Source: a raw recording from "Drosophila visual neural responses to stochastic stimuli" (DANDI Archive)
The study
The authors altered ion channel expression in single cell types of the fly motion-detection circuit and imaged neurons by two-photon microscopy during visual stimulation, to ask how input timing sets the speed tuning of motion detection. T4 cells (light edges) and T5 cells (dark edges) are direction-selective.

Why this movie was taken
By its label (T4T5_GC6f_Slo_IsolatedBars) it is a genetic control, with a slo overexpression transgene but no target cell type. It films the optic lobe of a living female fly, with GCaMP6f in T4 and T5 (brighter when calcium rises). Left: fluorescence. Right: dF/F against each pixel's 25th percentile in the clip, black -61.3%, white +559.2%. The clip covers 0 to 59.69 s in 195 frames, each averaging 4 raw frames (about 0.31 s), assuming 13 Hz; the series header says 3 Hz, taken to be an error. It is only raw frames 1-780 of 12762. The session included isolated bars, but what was shown when is not stored. Stripes or uniform flicker are probably stray stimulus light. Frames appear already motion-corrected; 243 raw frames were shifted back, so black margins and jumps can occur. Scale not recorded; orientation may be rotated or mirrored. The clip may be uneventful.

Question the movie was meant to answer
In this control fly, does calcium in T4 and T5 change during the visual stimulus session, and if so where, when and for how long?

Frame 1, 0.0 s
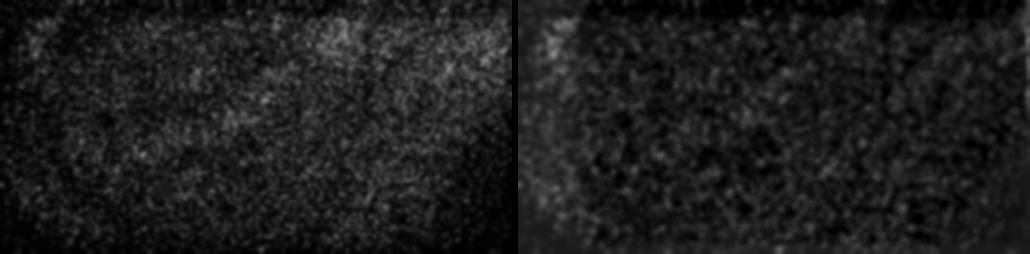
T4 and T5 neurons, the first strongly direction-selective cells in the fly's motion pathway, are near their resting calcium level as the clip opens. From other work, T4 dendrites in the medulla compare differently timed inputs from neighbouring points in visual space to detect moving light edges, while T5 dendrites in the lobula do the same for dark edges. Both send axons to the lobula plate, where four layers each carry one preferred direction. When inputs arrive in the preferred order, the cell depolarizes, voltage-gated channels admit calcium, and GCaMP6f brightens, lagging and outlasting the voltage change.

Slo is a calcium-activated potassium channel that could reshape input timing. Here its transgene has no driver in a target cell type, so the circuit should behave as wild type, giving a baseline for responses to isolated bars.

At this moment GCaMP6f is dim and grainy, with slightly brighter neuropil along a diagonal band and in patches on one side, probably reflecting denser labelled processes rather than activity. The dF/F is low and speckled, with no layer or column standing out; the raised patch at the tissue margin lies where baseline is weak and motion matters, so I would not call it a response.

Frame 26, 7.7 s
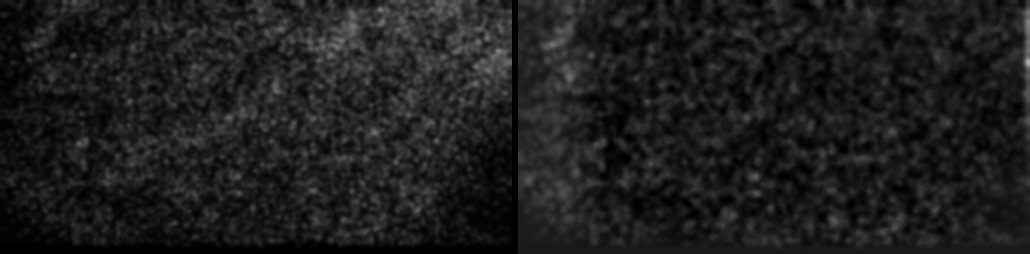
T4 and T5 show no sustained calcium rise over these eight seconds. The diagonal band and the denser neuropil beside it keep about the same dim GCaMP6f level, and no layer or column brightens beyond what movement explains. This fits cells whose inputs are not being driven in a preferred sequence. In other recordings T4 and T5 are largely quiet without motion or a local contrast change, but stimulus timing is unknown here, and a weak response could be buried in photon noise.

From about 0.6 to 3.4 s the tissue sits displaced, by about a tenth of the field's height, before drifting back. The dF/F then shows a dark stripe where the band normally lies and a bright corner patch beside the blanked strip. Both vanish once the resting tissue is shifted to match, so they are displacement and not inhibition or activity.

One tiny spot brightens in the neuropil near 6.5 s but is gone by the next frame. GCaMP6f in a driven process would usually fade over several frames, so chance noise is likelier than a brief calcium transient.

The raised dF/F at the tissue margin is lost when frame realignment blanks that strip after the opening, and it returns once the strip is back in view. That supports reading it as an unreliable baseline rather than neuronal activity.

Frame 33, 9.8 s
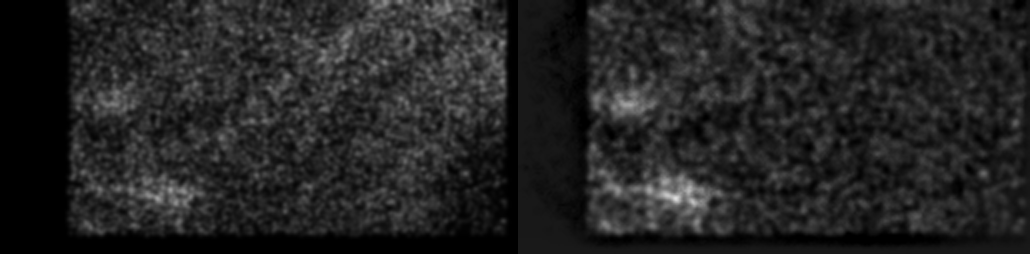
GCaMP6f brightens locally in T4/T5 neuropil, the first change here that outlasts frame noise, and probably reports a calcium rise. A thin curved strand is barely visible near the tissue margin at 8.6 s and clear by 8.9 s. It thickens through 9.8 s, while a separate patch above it emerges at 9.5 s and is clear by 9.8 s. The diagonal band and the rest of the neuropil show no local rise.

A subset of T4/T5 processes is probably being driven, perhaps by an edge crossing their part of visual space, with the second patch joining as its inputs arrive.

The whole field also starts to brighten after about 8 s, by the same amount in labelled neuropil and in the nearly unlabelled corner. Such an even rise cannot come from GCaMP6f, so it is probably stray stimulus light. It would mean that the screen is getting brighter just as the first response appears, which ties the response to the stimulus, although what is shown stays unknown.

The onset coincides with a blanked strip, but the tissue itself moves only about a fifth as far as the strip is wide, and the second patch grows while alignment is steady. That favours activity without excluding axial drift. Decay in place would strengthen the calcium reading.

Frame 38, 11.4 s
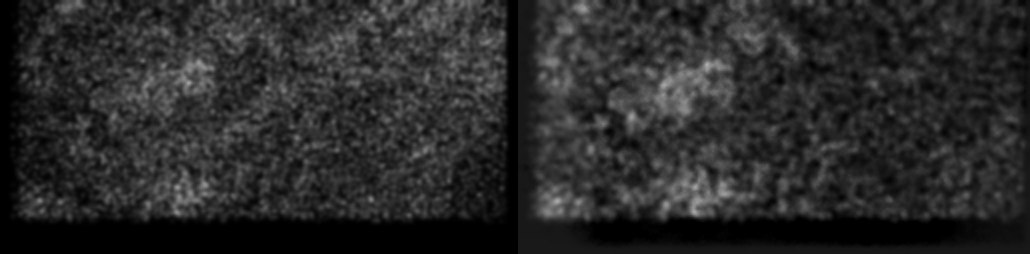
Calcium is probably rising and falling in separate groups of T4/T5 processes. The lower patch peaks near 10.2 s, then weakens by about a third by 11.4 s while keeping roughly its place. The upper patch meanwhile extends away from the tissue margin into an oblique strand, brightest at its inner end by 10.8 s and still raised, though broader, at 11.4 s. The diagonal band shows no comparable local rise.

Neighbouring columns sample neighbouring points in visual space, so an edge sweeping past could recruit processes in this order. That is still a guess, but the even field-wide brightening continues and has reached about 35% of resting brightness, as if the screen were still filling with light. A slow fade while this goes on would fit input that is weakening rather than abruptly stopped.

The band and dark corner on the far side stay within a small shift throughout, and the upper patch travels farther than the lower, so a simple sideways slide cannot explain them. A tilting focal plane still could, and the 11.1 s frame is smeared, but the new blanked strip at 11.4 s comes with little movement of the tissue itself.

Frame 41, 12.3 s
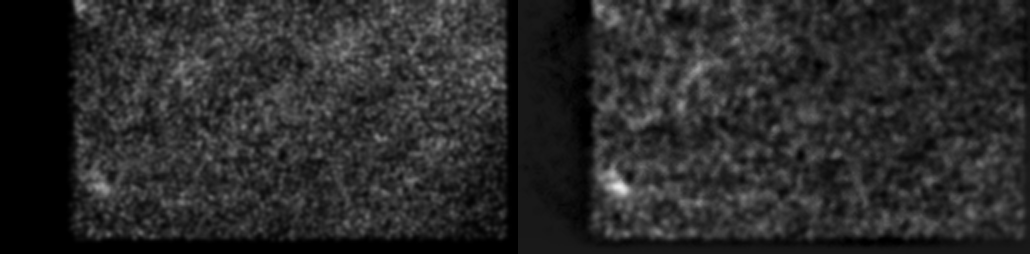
A new, compact group of T4/T5 processes probably undergoes a fast calcium rise as the two earlier groups fall back. The lower patch thins to a curved strand at 11.7 s and loses half its remaining signal by 12.0 s, while the upper one fades more gradually to a faint oblique trace at 12.3 s. At 12.0 s a short, intense segment lights up near the tissue margin, where the outer end of the lower strand had been, with a weaker line of raised dF/F running up the margin from it.

A rise within about one frame suits strong drive of a few cells, perhaps as an edge reaches their part of visual space. Part of its high dF/F is the field-wide stray light, now adding over 40% everywhere, but the segment stands far above that.

The segment keeps its place at 12.3 s although a strip beside it is newly blanked, so it belongs to the tissue and is not stray light. The tissue on the far side barely moves between these frames, so a sideways shift cannot create the segment; a focal shift remains possible.

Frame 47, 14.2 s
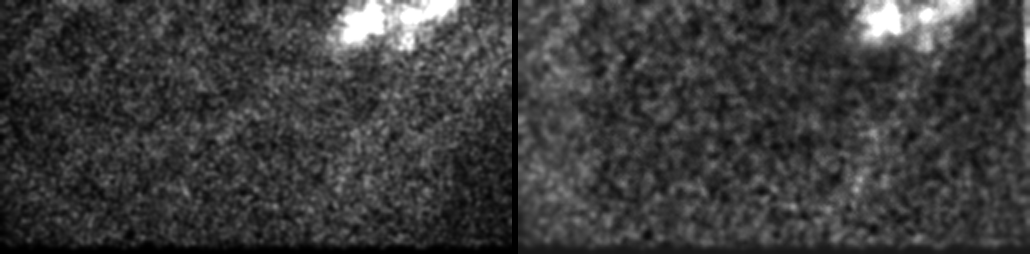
T4/T5 neuropil now shows its strongest signal so far, probably a large calcium rise in a group of processes far from the earlier ones. The compact segment near the tissue margin first weakens at 12.6 s and is lost by 12.9 s. That is fast but plausible for GCaMP6f after a brief drive, and leaves the tissue near baseline at 13.2 s.

At 13.5 s two adjoining lobes brighten near the upper end of the diagonal band. One leads, then the other overtakes it at 13.8 s and reaches the top of the dF/F scale by 14.2 s. A faint line of raised dF/F also extends below them, perhaps neighbouring processes being weakly recruited. Strong input to a few columns, such as a passing bar, could do this, but its timing is unknown.

The patch is absent at 12.9 s yet intense at 14.2 s, with similar sideways alignment, so lateral movement alone cannot explain it. Axial movement still could.

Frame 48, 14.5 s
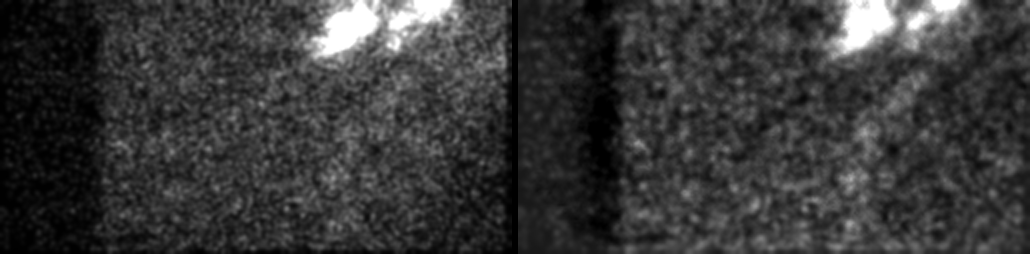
The driven group of T4/T5 processes probably holds its high calcium, since the larger lobe near the upper end of the diagonal band is broader at 14.5 s and saturates more of the dF/F scale. The adjoining lobe stays bright too. A signal lasting about a second from onset fits continued input or the slow decay of GCaMP6f, which outlasts the voltage change.

The faint line below the lobes persists and now looks more continuous. It has grown with the lobes since 13.8 s while its flanks stayed flat, which supports weak activity in neighbouring processes. The rest of the neuropil shows no local rise. Its dF/F is lifted by about three quarters, but the unlabelled corner brightens as much, so this is probably stray stimulus light near its maximum rather than a general calcium rise.

A strip on the opposite side is blanked in most of the raw frames averaged here, so its low dF/F is not inhibition. The lobes stay in place relative to the tissue, so they are not stray light. The strip is much wider than the tissue's own small displacement, so it does not show that the brain moved that far. The latest broadening could partly reflect smearing or a focal shift.

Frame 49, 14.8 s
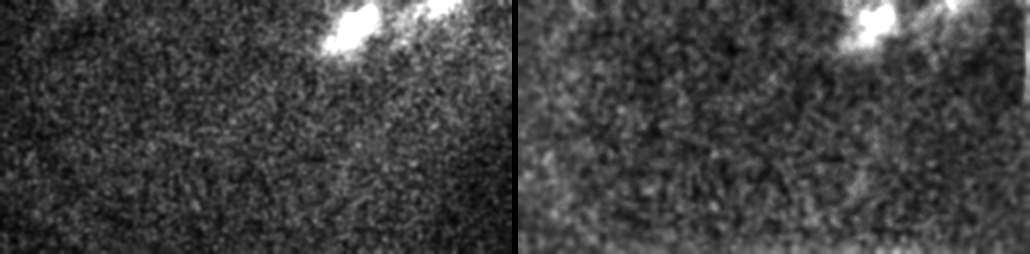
Calcium in the driven T4/T5 processes is probably starting to fall, about 1.3 s after onset. The larger lobe near the upper end of the diagonal band is still intense but narrower, and less of it saturates the dF/F scale. The adjoining lobe has shrunk more, by roughly a fifth, keeping mainly its outer part at the edge of the field. Unequal decline would fit groups of processes whose drive ended at different times, with GCaMP6f still reporting residual calcium.

The faint line below the lobes is dimmer and broken but still above its flanks, at about two thirds of its peak. Since it weakens alongside the lobes, weak activity in neighbouring processes remains the better reading, although scattered light from the bright lobes could contribute.

The blanked strip is back in view with no local response, confirming that its darkness was not inhibition. The larger lobe barely moves, so it belongs to the tissue, but small movements could account for some of the narrowing. Continued decay in place would favour calcium clearance.

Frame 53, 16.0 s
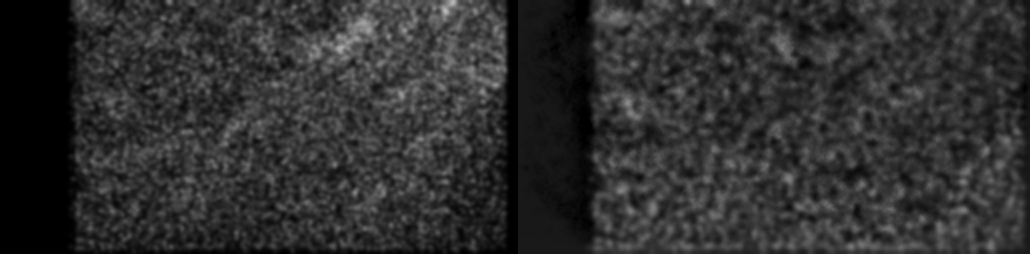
Calcium in the driven T4/T5 processes falls most of the way back, ending the strong part of a response that began at 13.5 s. The larger lobe keeps its place while it shrinks at 15.1 s, is down to half by 15.4 s and to under a third by 15.7 s. At 16.0 s about a fifth of the peak remains over the band, weak in dF/F but still visible in GCaMP6f. The adjoining lobe, already weaker, has lost about three quarters by 15.4 s. The signal was above half its peak for just under two seconds. Input to both groups has probably stopped, letting pumps and buffers clear calcium while GCaMP6f releases it. A fall over roughly a second suits this indicator after strong drive.

This is the decay in place that favours calcium clearance. It precedes the wide blanked strip at 16.0 s, and the tissue itself hardly shifts, although a small focal change is not excluded. No new group is recruited; the blanked strip carries no information about activity. The field-wide stray light has stopped rising, which fits a stimulus change that drove these cells while it lasted.

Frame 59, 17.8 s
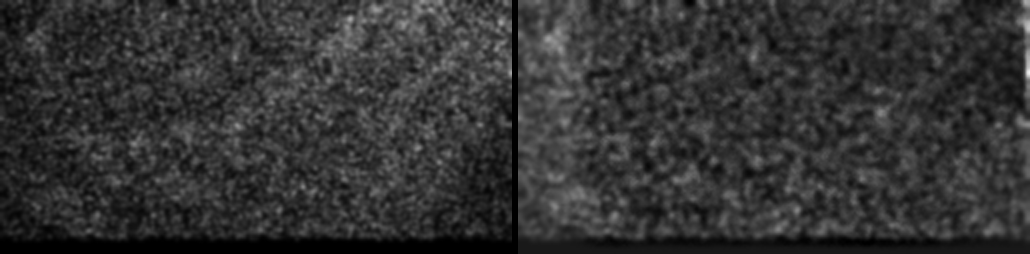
T4/T5 neuropil settles to rest after the strong response, with no new group of processes clearly recruited between 16.0 and 17.8 s. A weak remnant over the upper band fades by about 16.9 s, completing the decay, and the sites that responded earlier show no renewed rise. Effective input has therefore not returned at a detectable level, although weak calcium changes could still be hidden in the grain.

The whole field nevertheless stays bright, with dF/F raised by about 60% in labelled and unlabelled areas alike. This is probably steady stray light from a bright screen. T4 and T5 staying quiet under it fits cells that answer moving edges and not constant brightness.

Two tiny spots at 16.6 s are gone by the next frame. GCaMP6f in a strongly driven process would usually fade over several frames, so photon noise is likelier than a calcium transient.

The raised dF/F along the tissue margin at 17.2 and 17.8 s appears when that strip is in view. Its baseline is very low, partly because it is so often blanked, so the same stray light makes a large fractional change there. A small patch within it is slightly brighter in raw fluorescence too, but with the strip hidden at 17.5 s its time course cannot be followed.

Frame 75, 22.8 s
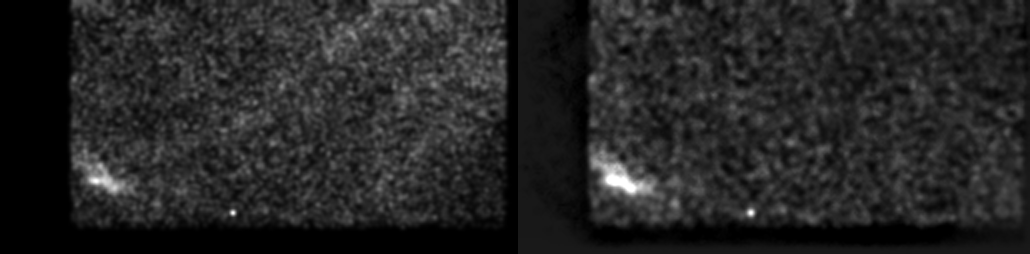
A new group of T4/T5 processes probably undergoes a strong calcium rise after about six seconds near rest. An elongated, oblique patch, absent at 21.8 s, appears at 22.5 s and is intense by 22.8 s in both GCaMP6f fluorescence and dF/F. It lies across the neuropil from the two lobes that responded at 13.5 s, so a different part of the array would be driven, perhaps by an edge reaching the points in visual space it samples. The diagonal band shows no local rise.

The patch is already present before the large realignment at 22.8 s, and the tissue hardly shifts, so that realignment did not create it. The blanked strip may hide its outer extent. Decay in place would again favour calcium.

The field-wide stray light was steady to about 20 s and is now declining, so the screen is probably darkening as this group responds. T5, which prefers darkening edges in other work (PMC5582866), could then be the source, but these frames cannot tell T4 from T5.

Before this, the small marginal patch seen at 17.8 s recurs, sharpening into a short streak at 20.3 s in raw fluorescence too. That suggests a real process there, though whether its calcium changes is unclear. The isolated bright point at 22.8 s is probably noise.

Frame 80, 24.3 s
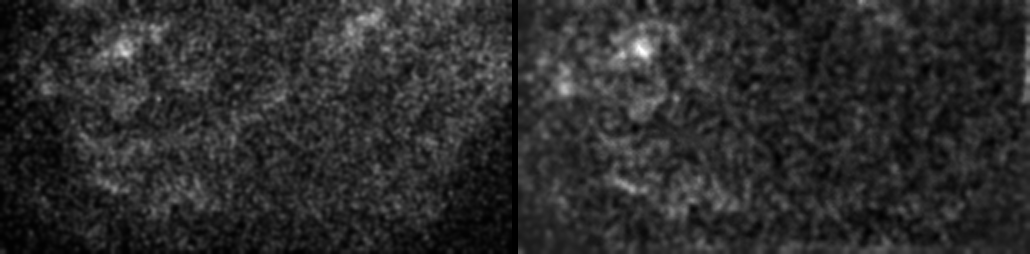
Calcium probably falls in the lower group of T4/T5 processes while a second group above it is recruited. The lower patch peaks and broadens at 23.1 s and extends inward to a separate spot at 23.4 s. It then dims at 23.7 s, is about a third of its peak by 24.0 s and is a faint trace at 24.3 s, a decay that GCaMP6f could follow once input stops. A faint oblique strand appears above it by 23.7 s, is brightest at 24.0 s and is still bright, though more compact, at 24.3 s.

The tissue's alignment stays nearly constant from 22.8 to 24.3 s, so sideways movement cannot produce this exchange. It favours calcium, although a tilting focal plane could still dim one site and brighten the other. The lower-then-upper order resembles the sequence after 8.6 s on the same side. The field-wide stray light was rising then and is falling now, so the stimulus was probably not identical.

At 24.3 s the blanked strip returns and another small raised spot appears toward the margin; its onset was hidden. The upper end of the diagonal band is also starting to brighten. Its dF/F rise is small because resting fluorescence there is high, so this is probably the weak beginning of another response.

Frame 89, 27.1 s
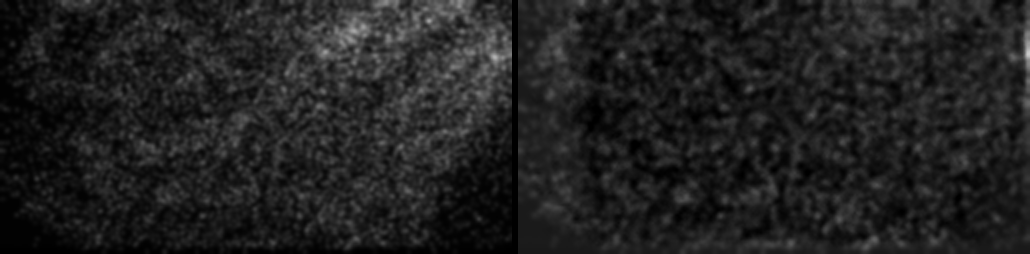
Calcium probably rises and falls in another group of T4/T5 processes, this time within the diagonal band, as the earlier upper group returns to baseline. That upper group has faded to a broad trace by 24.6 s and is nearly gone by 25.2 s. The band's upper end, already brightening, carries a clear strand at 24.9 s. A compact site farther down the band is then bright at 25.2 s and strongest at 25.5 s. By 25.8 s the strand has faded and a further lobe, lower along the band, has joined the site. Both weaken by 26.2 s, the lower lobe outlasts the first site at 26.5 s, and only a weak residue remains at 27.1 s.

Activity thus moves along the band from its upper end over about a second while the tissue is nearly still, as an edge recruiting neighbouring columns would produce, and its fading in place favours calcium clearance.

The field-wide stray light is near the end of its decline. Losing this even veil darkens the unlabelled corners and makes resting neuropil stand out, so the changed contrast at 27.1 s needs no focal shift. The raised margin fades more slowly, but its weak baseline keeps it ambiguous.

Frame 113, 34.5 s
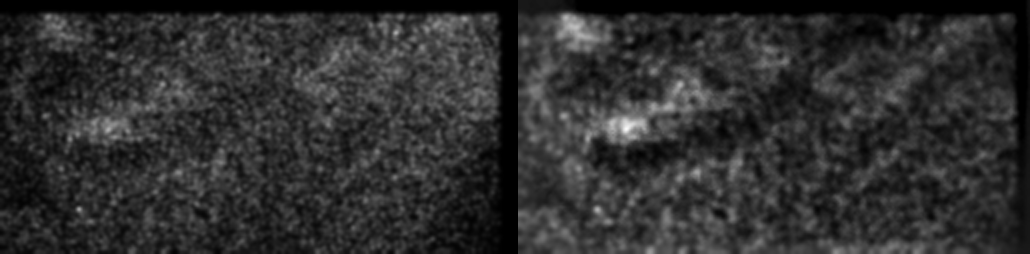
T4/T5 neuropil rests for about five seconds, then a strong calcium rise probably returns to the diagonal band. From 27.7 to 32.3 s the band keeps its faint resting GCaMP6f without a local rise, and stray light is at its minimum. At 32.6 s the upper band brightens, and by 32.9 s a compact site, an oblique strand and a group beyond them peak together, the most extensive response so far. Input to several neighbouring columns could do this. All have lost over half by 33.5 s and nearly all by 34.2 s, a plausible decay for GCaMP6f. The tissue was displaced before onset and kept about the same offset through this rise and fall, which favours calcium.

Across the neuropil, an oblique patch inside the band's curve builds from 33.8 s and is bright at 34.5 s, with another near the margin. Another group is probably responding. The dark dF/F just below the oblique patch is where the band normally lies. The band has moved down, away from the patch, and the patch is about twice as bright as any resting tissue that could have moved there, so displacement cannot account for it.

Formerly dark corners fill in after 34 s because the even stray light is rising again, so the screen is probably brightening.

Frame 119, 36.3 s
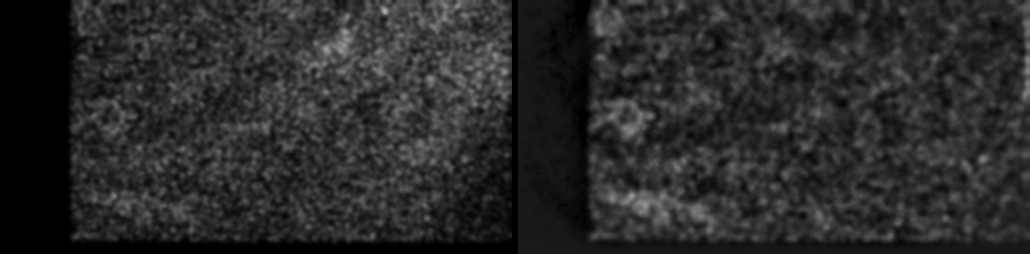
Calcium probably subsides in the oblique group of T4/T5 processes after a brief further rise. The patch peaks at 34.8 s, then weakens by about a third and breaks up through 35.4 s, as GCaMP6f would after a short drive. It contracts to a compact site at 35.7 s and is only a faint ring by 36.3 s. The ring could be a cell or process in cross-section, or grain.

The dark dF/F beneath the patch persists to about 35.4 s and fades as the tissue swings back. It marks the vacated place of the resting band, which has moved to the far side of it from the patch. The patch far exceeds displaced resting tissue, so its rise favours calcium; because the tissue is returning, the exact shape and speed of its decay are less secure.

Two small spots appear beside the patch at 35.7 s, but the blanked strip reaches them at 36.0 s, so their fate is unknown. A weak strand nearer the lower margin shows from 36.0 s and is in both measures at 36.3 s, perhaps newly recruited or newly focused. The bright spot in the upper diagonal band has little matching dF/F, so it is probably resting neuropil. The rest of the field keeps about 50% raised dF/F from stray light, with no general calcium rise.

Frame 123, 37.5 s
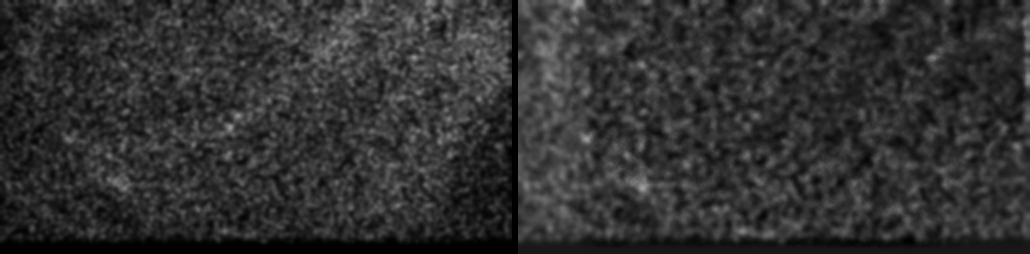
A small group of T4/T5 processes near the lower margin probably undergoes a brief, weak calcium rise that is fading by 37.5 s. The strand there at 36.3 s loses its inner part by 36.6 s, while a compact site at its outer end remains, is sharpest in GCaMP6f and dF/F at 36.9 s, then spreads at 37.2 s and is smaller and fainter at 37.5 s. Its roughly fixed place while alignment is nearly constant to 36.9 s favours a real process losing calcium as its drive ends, though a focal shift could also narrow the strand. The final dimming is less secure because the tissue is returning to its usual position.

The ring above it is gone by 36.6 s, and a similar shape appears elsewhere in the dF/F at 36.9 s, so grain now seems likelier than a cell in cross-section.

The diagonal band shows no local rise. The marginal strip's raised dF/F returns with its re-exposure, because stray light adds to a weak baseline there, and does not show recruitment.

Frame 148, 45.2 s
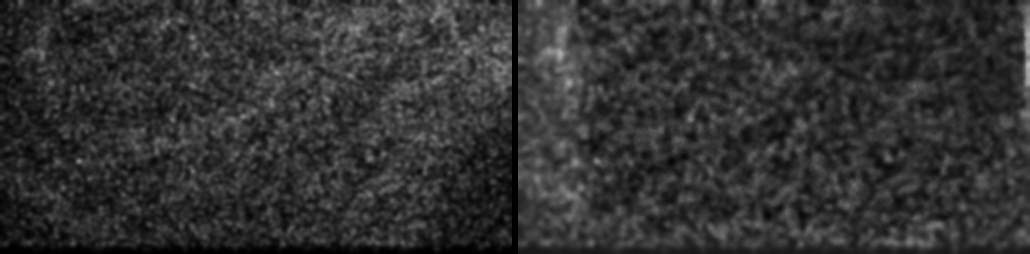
T4/T5 neuropil probably rests for most of these eight seconds, with no group of processes showing a rise like the earlier strong ones. The trace left by the weak response near the lower margin is gone by 38.8 s, completing its decay. The diagonal band keeps its resting GCaMP6f without a local rise, even at sites that responded at 25 and 33 s.

The field is not dark, however. Stray light holds dF/F about 50 to 60% up in labelled and unlabelled areas alike, nearly constant until it starts to fall at about 45 s. The screen is probably bright and unchanging, so the quiet fits direction-selective cells that need a moving edge. The same pairing of steady light with silence was seen from 17 to 20 s. A response shorter than about a second could be missed at this sampling, and the veil of light raises the grain.

Two sharp points at 44.0 s, near and within the band, are gone by 45.2 s, so photon noise is likelier than calcium.

A short streak near the upper outer margin at 45.2 s, faint in raw fluorescence too, resembles the one at 20.3 s. The strip was partly blanked near 41 s and has an unreliable baseline, so it is probably a resting process.

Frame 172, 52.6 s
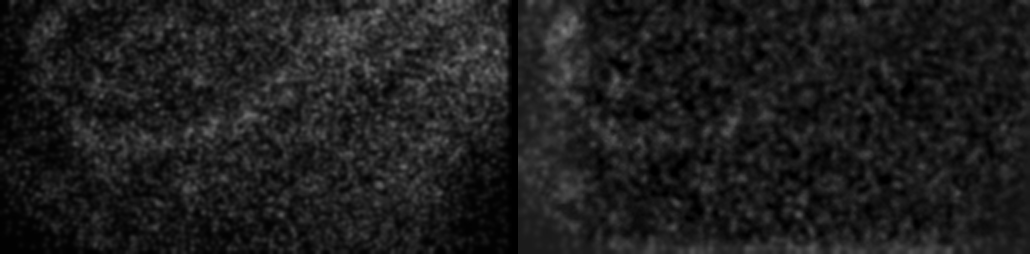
T4/T5 neuropil probably undergoes one of its broadest calcium rises here, then returns close to rest. At 46.5 s no group stands out. By 47.7 s a compact site is bright in both GCaMP6f and dF/F, just above the lower, marginal part of the diagonal band. At 48.0 s a second strand joins along the band itself, and the two are brightest together at 48.3 to 48.6 s. By 48.9 s activity has spread into a curved strand up the tissue margin, with a broader patch still raised inside the curve. An edge recruiting neighbouring columns could produce this inner-to-outer order. The inner patch is mostly lost by 49.8 s; the marginal strand peaks slightly later, stays high to 49.2 s and is back to its resting level by 52.6 s.

The tissue keeps its position throughout and no strip is blanked, so this rise and fall is good evidence for calcium. The even stray light is falling from about 45 to 51 s, so the screen was probably darkening as these cells responded. The band's hooked outline is sharp at 52.6 s because that veil has gone and not because focus changed.

The faint oblique strand near the lower margin, present from 48.0 s, is gone by 50.2 s and remains ambiguous. The lone sharp point is probably noise.

